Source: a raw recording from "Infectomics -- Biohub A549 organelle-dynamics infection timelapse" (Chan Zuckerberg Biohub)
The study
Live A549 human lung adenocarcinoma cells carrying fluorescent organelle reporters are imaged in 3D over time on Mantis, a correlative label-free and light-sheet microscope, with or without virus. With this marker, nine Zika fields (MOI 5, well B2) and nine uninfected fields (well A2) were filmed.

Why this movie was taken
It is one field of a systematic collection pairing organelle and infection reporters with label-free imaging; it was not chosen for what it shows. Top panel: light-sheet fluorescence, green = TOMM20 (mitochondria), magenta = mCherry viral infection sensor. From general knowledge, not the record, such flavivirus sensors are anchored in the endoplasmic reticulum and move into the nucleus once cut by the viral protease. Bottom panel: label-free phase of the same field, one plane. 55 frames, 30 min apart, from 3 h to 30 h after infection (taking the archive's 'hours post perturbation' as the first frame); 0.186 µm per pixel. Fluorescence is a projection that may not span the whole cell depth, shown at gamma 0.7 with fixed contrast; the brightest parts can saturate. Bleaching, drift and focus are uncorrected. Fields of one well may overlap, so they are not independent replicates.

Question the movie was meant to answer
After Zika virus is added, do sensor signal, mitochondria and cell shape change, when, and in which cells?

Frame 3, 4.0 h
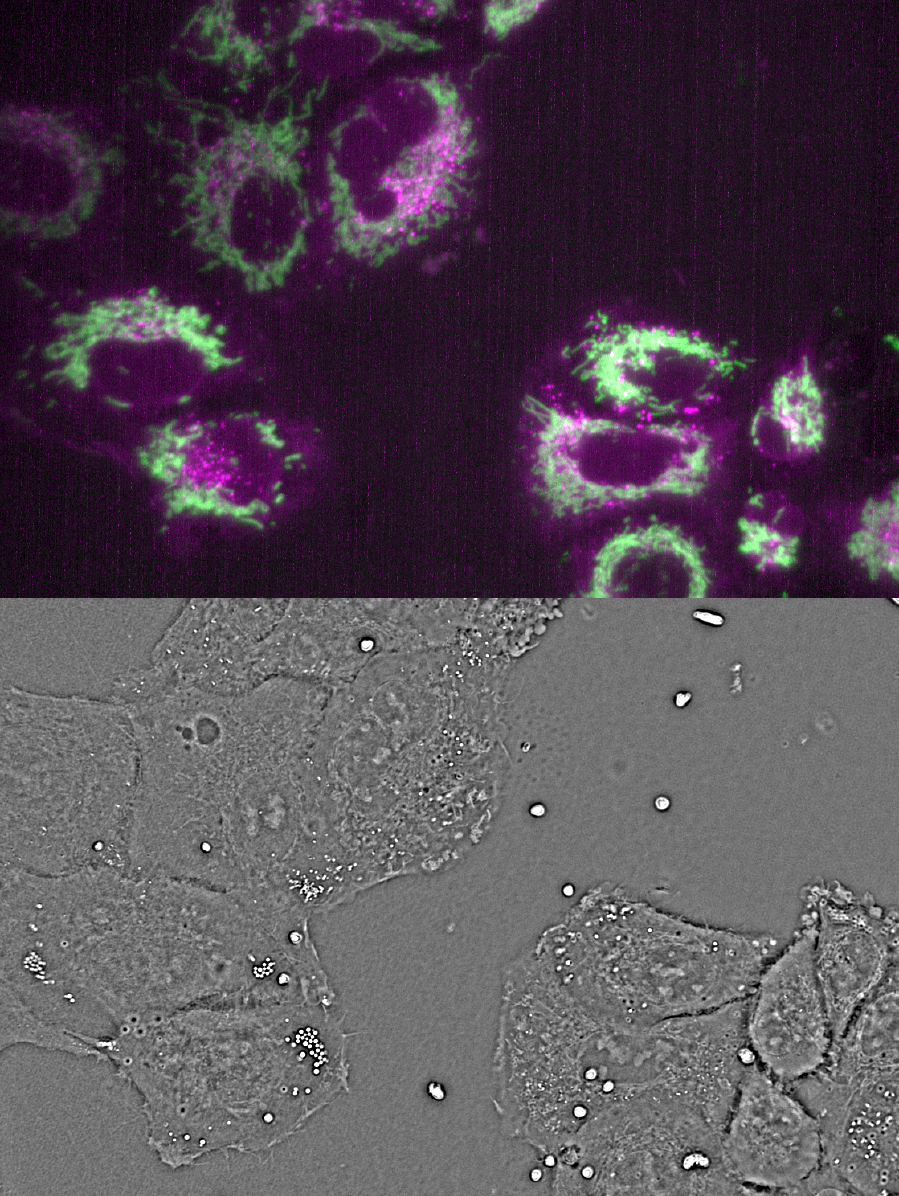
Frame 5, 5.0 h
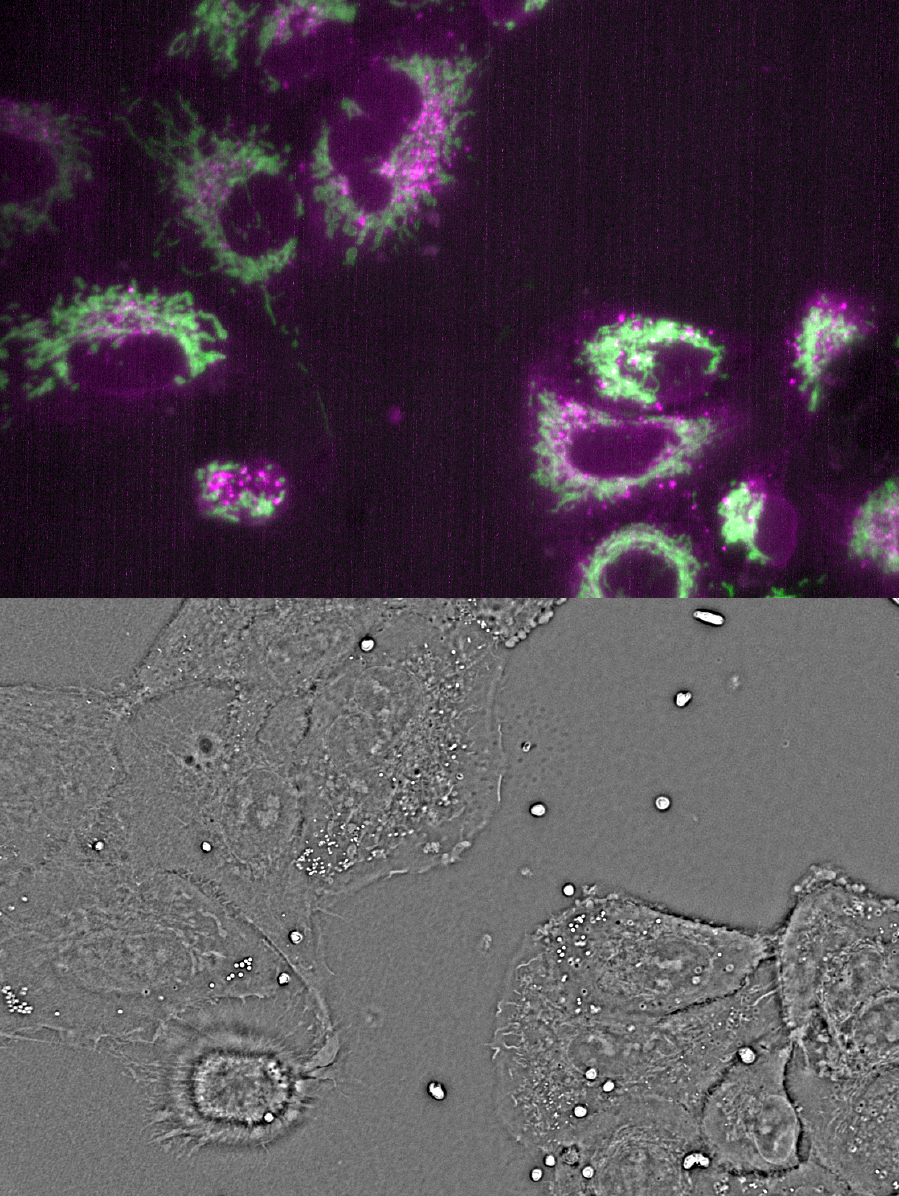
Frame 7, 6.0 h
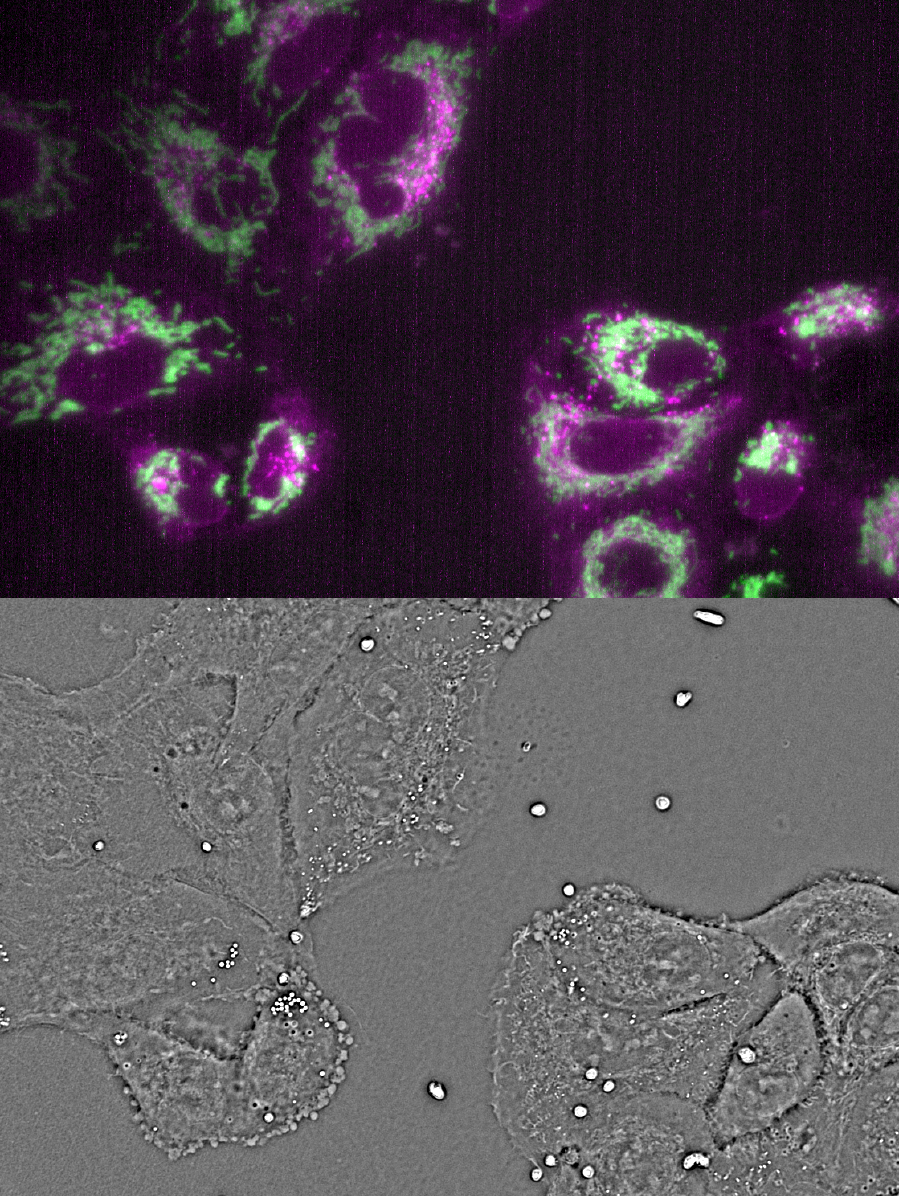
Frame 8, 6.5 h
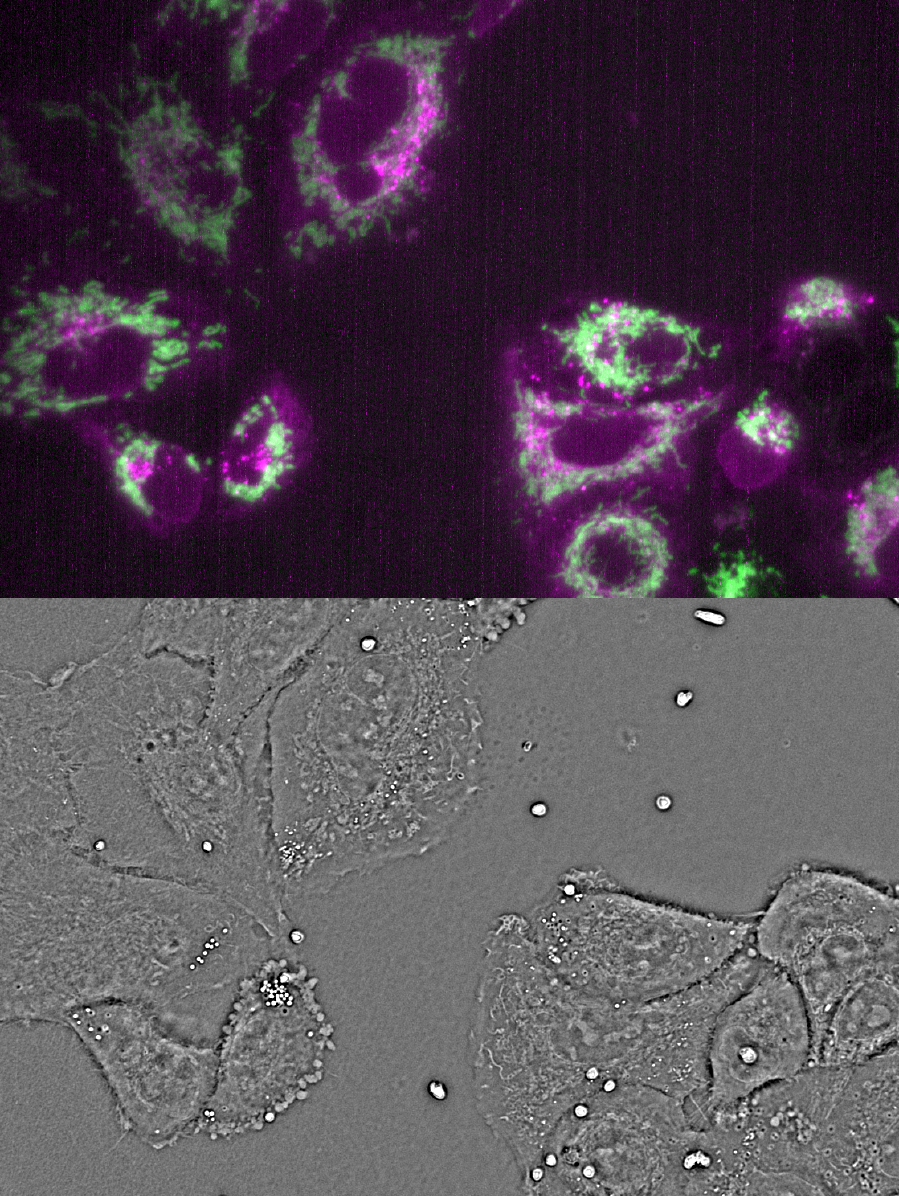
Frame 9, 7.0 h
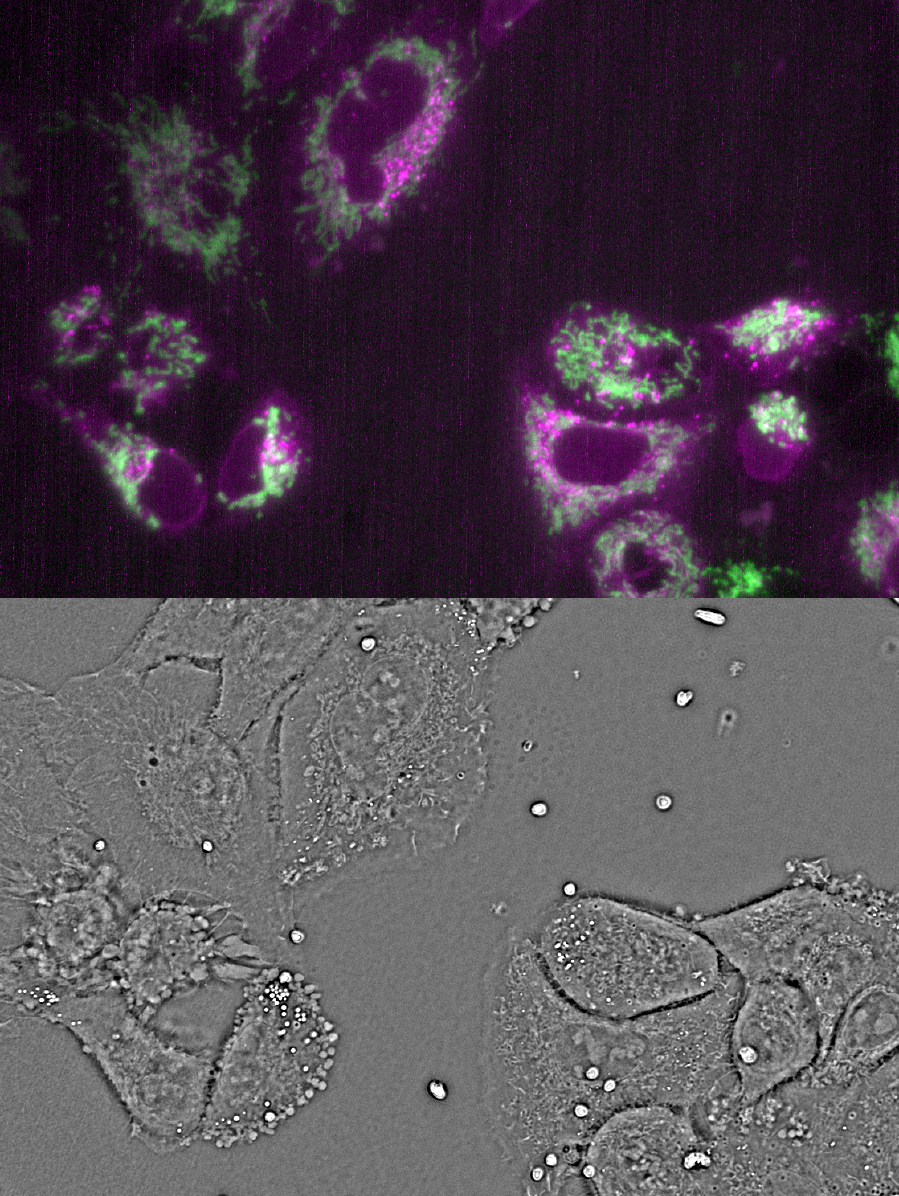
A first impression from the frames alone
Sister cells share sensor fate: most pairs fill together or stay dim together. Seen: both daughters of the 3.5 h division end with filled nuclei. Both daughters of the 5.5 h and 7.5 h divisions stay dim or rimmed while visible. The 7.0 h and 9.0 h pairs appear to fill in both members, though one 7.0 h daughter sits at the field edge. The 16.0 h pair both carry signal but at different strength. Known: with Poisson infection at a true MOI of 5, under 1% of cells should escape, so several dim cells are unexpected. Inference: the outcome may be set in the mother before division, by whether she was productively infected or by an inherited permissive or resistant state, and not independently in each daughter. Position, shared reporter level and few pairs are alternatives.

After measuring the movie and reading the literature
Sister cells mostly share Zika sensor fate
In one Zika-exposed well, 13 of 15 pairs of newly divided lung cancer cells had similar infection-sensor readings at 19.5 hours (11 of 14 at 25.5 hours), but one clearly followed pair split, and why sisters resemble each other was not tested.

What could not be tested comes first: there is no viral stain, one Zika well, and nuclei were seeded by hand without blinding. The cause of any likeness between sisters is therefore inference.

The question is whether two cells born from one mother after Zika addition share what the sensor does next. The mCherry sensor, by general knowledge, enters the nucleus once the viral protease cuts it. I measured nuclear over perinuclear mCherry. In one uninfected field all 19 measurements at 27 and 30 h stayed at 0.21-0.57.

In the main movie the first reader's account largely stands. The 3.5, 7.0, 9.0 and 16 h pairs fill in both daughters and the 5.5 h pair stays unfilled. The 7.5 h pair is unfilled on the left and borderline on the right. "Together" is not always simultaneous: the 3.5 h sisters fill apart in time.

Three of four further Zika fields gave usable pairs. Of 15 pairs with an unfilled mother, 13 were close at 19.5 h, and 11 of 14 at 25.5 h. The mean log difference was 0.25 against 0.81 when daughters were shuffled within fields (p = 0.0001), and later 0.30 against 0.86 (p = 0.0003). Sisters were closer to each other than to their own neighbours in 13 of 15 and 12 of 14. Without the movie that prompted the idea the effect remained but weakened (p = 0.0007, then 0.029). Counting filled versus unfilled gave little: p = 0.04 and 0.11.

One pair breaks the rule cleanly. In field 000002, daughters born at about 5 h lie side by side; one never fills through 30 h, the other fills from about 17-19 h. A presumed pair without a witnessed division also disagrees. The mother does not fix the outcome in every case.

The plainest account is that an infected mother hands infection to both daughters and an uninfected one to neither. A heritable state would look the same. Reporter amount is also more alike in sisters and correlates with the ratio, so it may contribute. Age alone fits less well: non-sister daughters born within half an hour differ more, though only two sets exist. Unfilled nuclei fell from 27 of 82 to 15 of 65, so a nominal MOI does not show resistance.

Projection and focus add error to single nuclei, and sisters of similar height could share it; they did not produce filled nuclei in the uninfected field. I think they are unlikely to explain the whole effect.

No paper comes with the record. The nearest work I opened shows heritable adenovirus susceptibility in A549 clones. What is left as new is small: witnessed sister pairs after a flavivirus, in one well.

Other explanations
1. Shared cell-cycle age. Division after infection changes HSV-1 expression, so same-age sisters might look alike. Against it, by hand from a check-24 values: non-sister daughters of the same field born within 0.5 h of each other differ more than sisters. 7.0 h vs 7.5 h pairs: mean |delta ln| 0.65 and 0.92 at the two times; Q1 vs Q2: 0.91 and 0.69; sisters 0.25 and 0.30. Only two such sets, and the second includes the split pair. About 15%.

2. Inherited reporter level. Total reporter is more alike in sisters (0.26 vs 0.45 for neighbours at 19.5 h; 0.33 vs 0.45 at 25.5 h) and correlates with N/C (r = 0.50, 0.37); N and C enter both. Probably contributes. Q2 sisters split from similar nuclear signal (N 231 and 246 at 5.5 h), though their cytoplasm differed (C 414 and 614). About 10-15% as main cause.

3. Local position. Sisters differ less than own neighbours within 220 px; under 10% as main cause.

4. Tracking, focus or projection artefact. Seeding was unblinded; some nuclei are out of plane. Strips were followed for six pairs in other fields (P1, P3, Q1-Q3, S4); Q4 partly, Q6 and S2 from montages only. Under 5% for the whole effect.

5. Resistance from the Poisson argument. exp(-5) = 0.7% is correct arithmetic, but unfilled nuclei fell from 27 of 82 to 15 of 65 (not the same set throughout). Late filling, an effective MOI below nominal, or weak reporter explain dim cells without resistance.

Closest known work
Nearest, PMC11542551 (opened, passages): clonal A549 populations differ in adenovirus susceptibility, a preexisting, at least transiently heritable state with memory over 9 weeks. Same: A549, heritable infection outcome. Differs: DNA virus, clones divided before infection; no sister tracking in the passages read. Left as new: witnessed sister pairs dividing after a flavivirus was added, read by a live sensor, with one discordant pair.

PMC9910831 (opened, passages): transiently heritable interferon responder fate; presumed sisters have similar IRF7 translocation, lineage not proven. Differs: mouse fibroblasts, poly(I:C).

PMC5676043 (opened, passages): HSV-1 time-lapse; cell cycle, density and velocity predict viral expression; division after infection slows it. No sister comparison in passages read.

PMC9640912 (opened, passages): ER-anchored flavivirus sensor moves to the nucleus in infected U2OS cells, not in mock. Same sensor principle; no sister comparison in passages read.

PMC6418128 and PMC6039982 (abstracts only): sister cells correlate in transcription; A549 lineage correlations under a toxin.

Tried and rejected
Against my reading:
- Yes/no concordance is weak and threshold dependent (p = 0.04, 0.11). Threshold splits: 3.5 h, 9.0 h, Q2 at 19.5 h; 7.5 h, Q2, Q6 at 25.5 h.
- Presumed pairs excluded because no division was seen: P2 disagrees (1.00 vs 0.31; 1.42 vs 0.49), R2 agrees. Adding both by hand raises the sister mean to about 0.30 and 0.34, still well below the shuffled values; the permutation was not rerun.
- Single time points are noisy: 9.0R reads 0.77, 1.62, 1.07 at 13.5-17.5 h and 16L drops to 0.71 at 21.5 h, probably from nuclear-centre or focus error.
- The signal outside the main movie weakens to p = 0.029 at 25.5 h.

Excluded: pairs whose mother was already filled (agreement trivial) and a pair without mCherry.
Field overlap: image correlation 0.30-0.54 vs 0.83 for an exact copied overlap; the montages show different cells, but small overlap is not excluded.
Onset times were not fitted. The phase check of the Q2 lineage returned no picture, so it rests on fluorescence. P values treat pairs as independent.

